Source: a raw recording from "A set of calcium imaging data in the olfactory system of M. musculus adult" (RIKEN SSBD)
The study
In vivo two-photon GCaMP imaging at several levels of the adult mouse olfactory system, comparing activity during nasal airflow (natural breathing, artificial sniffing or continuous flow) and during odors at several dilutions.

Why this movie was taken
It is one trial of a concentration series with valeraldehyde, benzaldehyde and blank trials. The mouse is tracheotomized, with artificial sniffing at one cycle per 0.6 s (inferred). The indicator is GCaMP3 (brighter when calcium rises) in olfactory bulb mitral/tufted cells, inferred to be their dendrites in glomeruli. Odor: valeraldehyde 1:2700, inferred from the file label. Stimulus times are not recorded; odor onset is inferred at about 55 s, and its end is unknown. Both panels show the same 509 x 24 µm strip, 0.66 µm per pixel. Top: gray fluorescence. Bottom: dF/F against the mean of 48-53 s, blurred: black no change, red +30%, yellow +80%, white +150% or more, blue -25%, cyan -50%. There are 207 frames, 0.106 s apart, each the mean of 3 scans, covering 48.0-69.8 s of a 73 s recording. Motion and bleaching are not corrected, so drift can mimic signal. No structure is labelled.

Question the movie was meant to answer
Does calcium in different parts of the strip change during the sniff cycles and around odor delivery, and if so where, when and in which direction?

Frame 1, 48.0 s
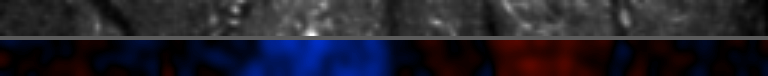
The strip crosses several territories in the mouse olfactory bulb, probably glomeruli, where mitral and tufted cells spread their apical dendritic tufts. In each glomerulus, sensory axons carrying one receptor type release glutamate onto those tufts, while periglomerular and short-axon cells shape the response by inhibition. Calcium enters through glutamate receptors and voltage-gated channels, and GCaMP3 reports it with a lag of some hundred milliseconds. Airflow alone can drive this circuit, because sensory neurons are known to be mechanosensitive to a degree that differs with receptor type [PMC13116878]. With the trachea bypassed, the artificial sniff sets nasal flow, so the experiment can ask how dilute valeraldehyde alters a rhythm that airflow may already impose.

No odor is expected yet, but the tissue is not uniform. Dendrites in a central territory roughly 90 µm wide average about 11% below their own 48-53 s mean, while a territory about 75 µm wide beyond the next one averages about 6% above its mean (probably underestimates, as the detector offset is still in the baseline). Both are glomerulus-sized, and their edges match dark gaps in the neuropil, probably vessels or borders between glomeruli. Neighbouring glomeruli are therefore probably at different phases of ongoing activity; the rest lie near baseline. One frame cannot show whether sniffing sets those phases, and tissue drift could contribute.

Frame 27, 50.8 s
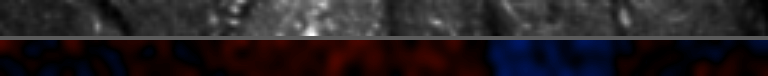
Dendrites in neighbouring glomerulus-sized territories are oscillating out of step before any odor is expected, at the pace of the artificial sniff. The central dendrites pass through more than four cycles by 50.8 s, swinging from about 11% below their mean to about 10% above, with peaks at 48.2, 48.8, 49.5, 50.0 and 50.6 s. That spacing of 0.60 s is the inferred sniff period, so sniff locking is well supported although airflow was not recorded. The next territory follows about 0.18 s later with swings of about 7% each way, and the far one about 0.28 s later with about 9%: one repeating order of central, middle, far. At 50.8 s the central dendrites are just past a peak.

Each airflow pulse therefore probably drives the three at different phases, through sensory inputs of differing mechanosensitivity or latency, with periglomerular inhibition perhaps shaping the falls. Fixed borders, lateral shifts within about 0.1 µm, staggered neighbours and flanking tissue that swings by only 2-3% argue against lateral drift; sniff-linked focus shifts remain possible. The imbalance at 48.0 s was thus one moment of a recurring cycle.

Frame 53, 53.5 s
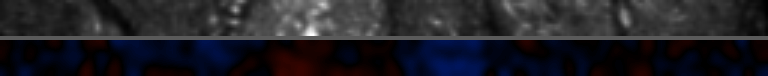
The mitral/tufted dendrites keep cycling through the same airflow rhythm, with no sign yet of a separate odor response. Near-matching states recur three inferred sniffs apart: 50.8 s resembles 52.6 s, and 51.7 s resembles 53.5 s. Within each cycle the central glomerulus rises first (high at 51.2 and 53.1 s), the middle one peaks next (50.9 and 52.7 s), and the far one comes last (52.1 s, when the central one is about 11% below its mean). Period, order and delays stay as they were, which strengthens the case for sniff locking.

Calcium reverses within fractions of a cycle, so excitation probably arrives in a brief volley, and clearance plus inhibition lets it fall before the next. Input timing, differing by receptor type, probably sets the order. At 53.5 s the middle glomerulus is low, about 6% below its mean, while its neighbours are near baseline, another moment of that cycle.

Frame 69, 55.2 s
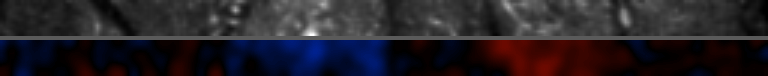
The mitral/tufted dendrites are still following the airflow cycle, and no odor response stands apart from it, although 55.2 s is close to the inferred onset. One passage of the cycle is visible: dendrites of the middle glomerulus are raised at 53.8 s with the far ones beginning to join, then by 54.0 s the middle has fallen, the far stays slightly raised and the central is about 11% low. The 54.0 s pattern returns at 55.2 s, two inferred sniffs later. It also matches 48.0 s, twelve sniffs earlier, which supports a stable 0.6 s drive.

The far rise at 55.2 s, about 8%, exceeds that at 54.0 s but lies within its pre-odor range of 8-12%, so I read it as sniff-driven. Odor still has to reach the epithelium and GCaMP3 lags, so silence here is uninformative about sensitivity.

Tissue beside the central glomerulus weakly follows its swings, falling about 4% at 54.0 s and rising 3% at 54.9 s; shared airflow input, out-of-focus neuropil or a small focus shift could explain it.

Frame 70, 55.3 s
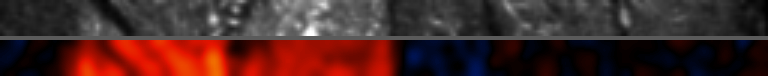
Mitral/tufted dendrites now respond far beyond the airflow rhythm, probably to the first sniff carrying valeraldehyde. Within about 0.1 s, the neuropil beside the central territory, until now near baseline, rises to roughly 25-30% above its mean across about 100 µm, one large glomerulus or two. The central dendrites swing from about 7% below to around 20% above, twice their usual sniff peak.

Central calcium was due to rise at this sniff phase, so odor is probably adding to an airflow-driven volley there. The flank has shown no comparable swing, which makes it the stronger evidence for receptor-specific input. In the blank trial of the same series the flank does not rise at this time and the central dendrites fall, so the start of delivery alone does not explain either rise. Synchronized glutamate release from sensory axons probably depolarizes the tufts and opens calcium channels.

The middle dendrites stay slightly low and the far ones fall to baseline, as expected after their airflow peak. Landmarks hold their places and the active edge follows the central-middle border, which argues against lateral drift. The flank's weak earlier swings may therefore have been its own airflow input. Later sniffs must show whether the response repeats.

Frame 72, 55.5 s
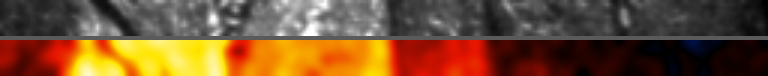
Mitral/tufted dendrites in the flank and central territories keep loading calcium through this first strong sniff, well past their airflow-driven range. In 0.2 s the flank climbs from about 25-30% to roughly 85-95% above its mean, and the central dendrites from about 20% to 60%. The central rise is now about five times its earlier sniff peaks, which strengthens the case for added odor input. Both climbs slow after 55.4 s, probably because the sensory volley is ending while GCaMP3 catches up; inhibition may contribute.

The middle dendrites go from slightly low to about 27% above their mean. They are due to rise at this phase, but their airflow peaks never exceeded about 10%, so odor is probably adding here too. The far dendrites dip slightly, then edge to about 6% above their mean as their own airflow phase approaches. Tissue outside the flank rises weakly, by about 17%, only at 55.5 s. It stayed flat while the flank was already bright at 55.4 s, so spill-over light alone fits poorly; later or weaker input is possible. The sharp borders suggest that calcium is recruited glomerulus by glomerulus rather than spreading between them.

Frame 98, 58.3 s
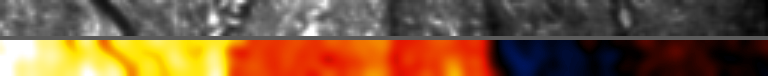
Valeraldehyde now probably holds mitral/tufted dendrites in a sustained response across four territories, while a fifth, the far one, answers only briefly. Flank dendrites peak near 135% around 55.9 s, then settle at about 90-105%; central ones peak near 80% and fall to about 40%. Receptor adaptation and feedback inhibition of sensory terminals probably trim the first volley, while calcium incompletely cleared between sniffs keeps the plateau.

Tissue outside the flank lags but reaches about 150% or more by 56.3-56.5 s and becomes the strongest, with a sharp border at 56.9 s. It is probably a separate glomerulus with slower input. The middle dendrites reach nearly 80% and then swing between about 35% and 70% with each sniff, so odor clearly adds to their airflow rhythm.

The far dendrites jump to about 40% above their mean at 55.7 and again at 56.3 s, four times their airflow peak, then reach only 26% at 56.9 s and 15% at 57.4 s. These peaks fall between those of the middle dendrites, so spill-over light does not explain them. The far dendrites then dip about 3-6% below their mean at 57.8 and 58.3 s. Odor therefore probably excites this glomerulus for a few sniffs before adaptation or inhibition cancels the drive. Tissue beyond them rises to about 20% over the same first two sniffs and fades by 57.2 s.

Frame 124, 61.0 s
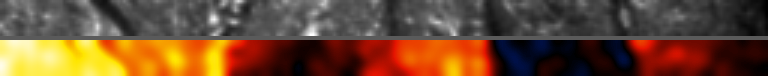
Mitral/tufted dendrites keep following the sniff on top of the odor plateau, while that plateau slowly sinks. Central and flank dendrites swing almost together, about 0.04 s apart: both are lower at 58.7 and 59.2-59.3 s, recover by 59.6 and 60.1 s, then fall again, the central to about 10% by 61.0 s. Most of that last fall is therefore probably cyclic. Comparing moments three inferred sniffs apart isolates the slower loss: from 59.2 to 61.0 s the central falls from about 22% to 10%, and the outer glomerulus also weakens, its sniff peaks sinking from about 140% to 120-125%. Receptor adaptation, presynaptic inhibition or declining odor delivery could cause this.

The middle dendrites swing between about 30% and 68% above their mean without much loss. The far dendrites keep their airflow phase, peaking near baseline at 60.0 and 60.5 s, but their troughs deepen to about 12% below their mean by 60.8 s. Their rhythm is intact on a sinking baseline, so a sniff-phase shift is unlikely; reduced sensory drive or inhibition could lower it, and slow focus drift is possible. Tissue beyond them now rises again, with sniff-linked peaks growing from about 8% to 16%, later in the cycle than most.

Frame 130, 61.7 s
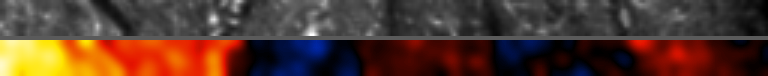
The odor-evoked plateau starts to collapse, first in the middle glomerulus, probably because valeraldehyde delivery ends near 61.2 s. In the blank trial of the same series, a central suppression that begins at 55.2 s lifts at 61.2-61.3 s, which points to the same closing time. Here the middle dendrites manage only about 34% at their next sniff peak, against about 60% one sniff earlier, and drop to 9% by 61.7 s.

The other dendrites still follow the sniff through one whole cycle. Central ones climb from about 10% to 27% by 61.2 s, then fall to just below their mean by 61.7 s. The flank rises to about 77% at 61.3 s before dropping to about 40%. The outer glomerulus runs later, dimming until 61.4 s as the flank peaks and falls, then recovering. This lag supports a separate input. At 61.7 s all four responding territories are lower than one sniff earlier; with less odor the drive weakens, and adaptation or presynaptic inhibition could add to that.

The far dendrites sink to about 13% below their mean at 61.4 s and return to just below baseline by 61.7 s, their usual phase on a lowered baseline. Reduced drive or inhibition could explain it; slow focus drift remains possible.

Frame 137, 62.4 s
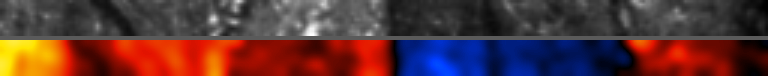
Mitral/tufted dendrites of the middle glomerulus now switch from residual excitation to suppression, while their neighbours keep following the sniff. Middle calcium crosses its mean at about 61.8 s and is about 15-17% low from 62.2 to 62.4 s. Central dendrites peak near 23% at 61.9 s, return to about baseline and rise again by 62.4 s, so airflow drive persists. Before odor, the middle peak followed the central one; here it is nearly missing. In other mice, suppressed calcium in mitral/tufted dendrites nearly always accompanied a drop in glutamate input [PMC8059884], so sensory-neuron adaptation or lasting presynaptic inhibition probably weakens that input here; cellular afterhyperpolarization could contribute. The sharp central-middle border argues against lateral drift, but a focus change remains possible.

The flank now proves to be two territories, divided near the oblique vessel. Dendrites between the vessel and the outer glomerulus fall from about 45% to 11% with little sniff rhythm, whereas those beside the central glomerulus still peak near 63% at 62.0 s. They probably belong to different glomeruli whose odor drive ends at different speeds.

The far dendrites stay about 4-15% below their mean through another cycle. The outer glomerulus recovers only to about 76%, against about 102% one sniff earlier, so its odor response is still sinking.

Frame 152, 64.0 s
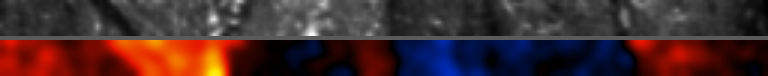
Mitral/tufted dendrites now divide by glomerulus: the outer response decays, the flank beside the central glomerulus largely holds, and the middle stays suppressed. At successive sniff peaks, outer calcium drops from about 58% above its mean at 62.9 s to 42% at 63.6 s, while the flank reaches about 65% at both 62.6 and 63.2 s and 58% at 63.8 s. Across the vessel, the other part of the flank is down to about 10%. Separate decay argues against fading odor alone and suggests receptor-specific adaptation, odor unbinding or presynaptic inhibition. Central swings keep their airflow size but still ride high, peaking at 20-27% and falling to about baseline.

The middle dendrites stay about 10-18% low through nearly three more sniffs. They rise only a few percent at 63.4 and 64.0 s, when a 0.6 s cycle predicts their airflow peak. Their airflow input is therefore probably much reduced rather than absent. The far dendrites differ: they swing between about 16% and 4% below their mean, highest near their old airflow phase (62.9, 63.5 s). Airflow probably still drives them from a lowered baseline, with somewhat smaller swings than before odor, though slow focus drift could contribute. Tissue beyond them rises to about 24% at 62.9 and 63.6 s, supporting its own sniff-linked input.

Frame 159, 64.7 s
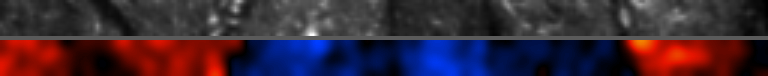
Mitral/tufted dendrites of the flank now lose their odor response faster, while the central ones return to a purely airflow-sized rhythm. One inferred sniff apart, flank calcium drops from about 32% above its mean at 64.1 s to 18% at 64.7 s, and its peak falls from 58% to 44%. The outer glomerulus sinks as well, from about 34% to 20% over the same sniff. Less odor, odor unbinding or adaptation could now be acting on both; their separate timing still suggests receptor-specific decay.

Central dendrites peak near 16% at 64.3 s and fall to about 10% below their mean by 64.7 s, the depth of their pre-odor trough. With residual odor calcium apparently cleared, each airflow volley again stands nearly alone.

The middle dendrites stay about 11-16% low through another full sniff, so their suppression probably outlasts most odor excitation next door. The far dendrites are least low at 64.1 and 64.6-64.7 s, and tissue beyond rises to about 20% then, continuing the sniff-linked pattern.

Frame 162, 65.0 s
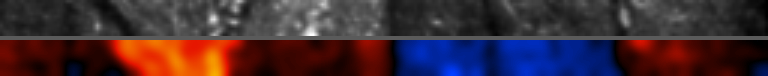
One airflow volley again excites the mitral/tufted dendrites glomerulus by glomerulus, with the central ones leading the flank. Central calcium jumps from about 10% below its mean to slightly above it by 64.8 s, peaks near 13% at 64.9 s, then begins to ease. The flank stays at 18% until 64.8 s, then climbs to about 43% by 65.0 s. On the odor plateau the two were only about 0.04 s apart; the lag is now nearly 0.1 s, probably because the weakening odor-driven part of the flank's input arrives later or less sharply.

The flank's peak is close to the previous sniff's 44%, so its response is weakened rather than lost; odor may still add to its volley. The outer glomerulus meanwhile drops from about 20% to 9%, but part of that is its own later cycle.

The middle dendrites stay about 15-17% low beside the rising central ones, consistent with continued suppression. The far dendrites sink from about 5% to 14% below their mean as tissue beyond them also falls, matching their earlier sniff-linked descent.

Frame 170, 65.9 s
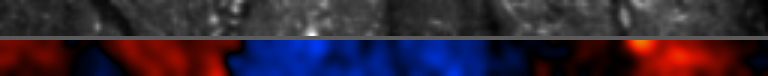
Mitral/tufted dendrites keep following airflow through another one and a half inferred sniffs, while the far glomerulus slowly regains its sniff peaks. Far calcium is highest near its old airflow phase, and those high points rise from about 4% below its mean at 64.6 s to 1% below at 65.3 s and baseline by 65.9 s, with troughs still 12-13% low. The change is small, but it fits recovering sensory drive or fading inhibition; slow focus drift is not excluded.

The middle dendrites remain low, but are least so (about 10-11%) at 65.2 and 65.8 s, just after central peaks at 64.9 and 65.6 s. The pre-odor order of central, middle, far thus weakly reappears, so their airflow input is probably reduced rather than lost.

The flank's peak falls to about 31%, clearly below the last sniff's 43%. The outer glomerulus returns only from about 5% to 11% by 65.4 s: part of its drop at 65.0 s was cyclic, but its odor response is nearly spent.

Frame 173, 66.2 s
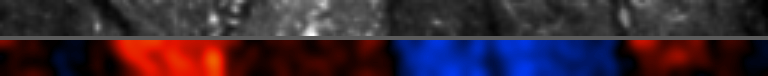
Mitral/tufted dendrites take another airflow volley in the familiar order, central then flank, while the far ones fall away from theirs. Central calcium rises from about 13% below its mean at 65.9 s to about 6% above it by 66.1 s and levels off. The flank begins climbing only after 66.0 s and reaches about 30% at 66.2 s, so the lag of nearly 0.1 s repeats, probably from different sensory latencies. The outer glomerulus, on its later cycle, drops from about 11% to 3%.

The far dendrites slide from baseline to about 14% below their mean within 0.3 s, as deep as at 65.0 s. Their sniff peaks have recovered more than this trough, so the rhythm itself is regaining size while its mean stays low. Fading presynaptic inhibition of their sensory terminals, or recovery of the sensory neurons, could explain that. Tissue beyond them falls alongside, from about 20% to 8%.

The middle dendrites dip again to about 16% low, where their reduced rhythm would place them before the next small rise.

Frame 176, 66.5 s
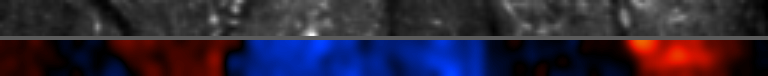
Mitral/tufted dendrites now pass through the second half of the sniff, with calcium clearing from the central and flank glomeruli as airflow excites the far ones. Central calcium falls from about 5% above its mean to 16% below by 66.5 s. The flank eases only from 30% to 26% by 66.3 s, then drops to about 9%, so it lags on the fall as on the rise. That favours a shifted input volley over slower calcium clearance alone.

The far dendrites climb from about 14% low to near baseline, repeating their 65.9 s peak one inferred sniff later. Airflow excitation there thus remains restored, though it is not yet above the pre-odor mean. The middle dendrites ease only slightly at 66.3-66.4 s, when a small rise was due, and sink again; their input is probably still reduced.

Tissue beyond the far glomerulus rises from about 8% to 20%, matching its recent peaks. It was near baseline and almost without rhythm before odor, so a slow odor effect is probably enlarging its airflow response. The stronger valeraldehyde trials of the same series show a larger late rise at the same place, which fits an odor effect better than focus drift.

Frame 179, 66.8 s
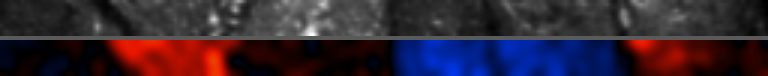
Another airflow volley reaches the mitral/tufted dendrites in the same order, while the outer glomerulus finally loses its measurable odor response. Central calcium rises from about 16% below its mean at 66.5 s to 6% above by 66.7 s, one inferred sniff after its last peak, then eases slightly. The flank stays near 9% until 66.6 s and reaches about 24% by 66.8 s, so the lag repeats and its peak keeps shrinking from the last sniff's 30%. A small odor residue may still enlarge that volley, although slow focus drift could also raise its baseline.

The outer glomerulus falls from about 4% to baseline, just below its level one sniff earlier. Calcium there now clears fully between sniffs, probably because its odor input has ended or been suppressed.

The far dendrites sink again from near baseline to about 13% low, and tissue beyond them falls from about 20% to 11%. The middle dendrites remain about 15-18% low without a clear rise, so their input is probably still reduced.

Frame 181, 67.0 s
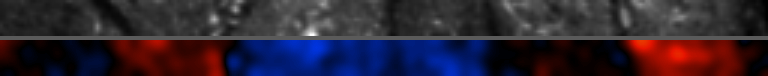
Mitral/tufted dendrites pass the airflow volley on again: central and flank glomeruli clear calcium as the far ones take their turn. Central calcium falls from about 2% above its mean to 12% below by 67.0 s, and the flank from about 24% to 11%, near its low of 9% one inferred sniff earlier. The central dendrites began easing about one sample before the flank, so the lag of nearly 0.1 s holds on this fall too.

The far dendrites rise from about 13% low to baseline or just above, so their airflow peak stays recovered. Tissue beyond them stays near 10% until 66.9 s, then reaches about 18%. This delay suggests a separate, later input rather than one shared focus shift.

The outer glomerulus stays near baseline when its later recovery was due, consistent with lost odor drive. The middle dendrites ease only slightly, remaining about 11-12% low; their input is probably still reduced.

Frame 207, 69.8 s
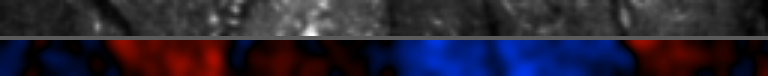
The mitral/tufted dendrites end the record back on an airflow rhythm, with residual differences between glomeruli. Moments three inferred sniffs apart nearly match: at 67.0 and 68.8 s the central dendrites sit about 12-14% below their mean with the far ones just above theirs, and at 68.0 and 69.8 s the central are about 2-4% above with the far about 12% below. At 68.4 s the central dendrites are already recovering while the flank is still low, consistent with their earlier input.

Flank calcium, however, drops from about 20% to 12% between 68.0 and 69.8 s, so its decay continues. Residual odor input is probably still fading. Tissue beyond the far glomerulus also weakens, its sniff peaks falling from about 21% to 14%, which fits a waning after-effect.

The outer dendrites stay near or slightly below baseline. The middle ones remain about 9-17% low, least so at 68.9 and 69.4 s, with less than half their pre-odor swing, so weakened airflow input probably persists there. In the blank trial of the same series they stay within about 5% of baseline with a full rhythm, and a stronger valeraldehyde trial ends equally low, so bleaching or routine focus drift probably contributes little.

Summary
Sensory axons drive mitral/tufted dendrites within each olfactory bulb glomerulus, while local inhibition probably shapes the response; GCaMP3 reports the resulting calcium with a lag. From 48.0 to 55.2 s, three neighbouring territories, probably glomeruli, cycled every 0.60 s by about 7-11% each way, in the order central, middle, far, consistent with the inferred sniff.

At 55.3 s the flank and central dendrites rose abruptly, probably on the first sniff carrying valeraldehyde. The flank neared 135% above its mean by about 55.9 s, and the slower outer territory reached about 150% or more by 56.5 s. The far dendrites joined for a few sniffs, reaching about 40% at 55.7 and 56.3 s. Calcium elsewhere stayed high with sniff modulation on top until about 61.2 s, when delivery probably ended, then decayed separately in each territory. The part of the flank between a vessel and the outer territory dropped to about 11% by 62.4 s; the outer response was gone by 66.8 s; the flank beside the central territory kept about 12% at 69.8 s.

Middle dendrites switched from excitation to below their mean at about 61.8 s and stayed low with a weak rhythm. Far dendrites sank below their mean after their brief excitation; their sniff peaks returned to baseline by 65.9 s. Tissue beyond them, almost silent before odor, developed a late sniff-linked rise. Receptor-specific input, adaptation and inhibition could explain these differences.

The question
Largely answered. Calcium clearly changes by territory. Before odor, central and far dendrites swing nearly oppositely by about 10% with a 0.60 s period. At the inferred odor onset, flank, central, outer, middle and far dendrites all rise (55.3-56.5 s); the far rise fades within about 2 s and turns to a shallow decrease. Middle dendrites reverse after 61.8 s, and opposite-signed residues remain at 69.8 s.

Sharp, stable borders and lateral shifts within about 0.2 µm argue against lateral drift. The blank trial shows airflow rhythm but no large rises at 55.3 s. It is not inert: central dendrites fall by about a third from 55.2 to 61.2 s, so delivery itself may alter airflow or leave residual odor, and the central rise here runs against that. Stronger valeraldehyde trials repeat the far transient; the 1:900 trial also repeats the late middle decrease, which the blank lacks. Without recorded sniff and valve times or same-dose repeats, causes remain inferences. The slow far decrease is least certain, because focus and bleaching are uncorrected and the blank's far region is not well matched.

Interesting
1. Neighbouring glomeruli peak in a repeatable order, the middle about 0.18 s and the far about 0.29 s after the central; the flank trails the central by about 0.04 s during odor and 0.07-0.1 s afterwards. Receptor types may differ in mechanosensitivity or latency. I am confident of the order, less of its cause. Recording airflow, varying sniff rate and imaging sensory terminals would test it.

2. Middle dendrites go from excitation to about 14% suppression lasting to the end, nearly 8 s, with less than half their airflow swing. Suppressed mitral/tufted calcium has elsewhere usually accompanied reduced glutamate input [PMC8059884], so sensory adaptation or presynaptic inhibition is more likely than lateral inhibition. My confidence is high for the change, low for the mechanism. Imaging terminals or glutamate, a calcium-independent reference fluorophore and GABA-B blockade would separate these.

3. The flank, nearly silent to airflow before odor, still follows the sniff with peaks near 24% at 66.8 s, after the outer response has ended. The blank trial shows a smaller rise of the flank after delivery, so part may be a rebound; lingering odorant or lasting sensitization could enlarge it. I am confident of the persistence, unsure of the cause. An odor sensor in the nose, longer recordings and repeated concentrations would discriminate.

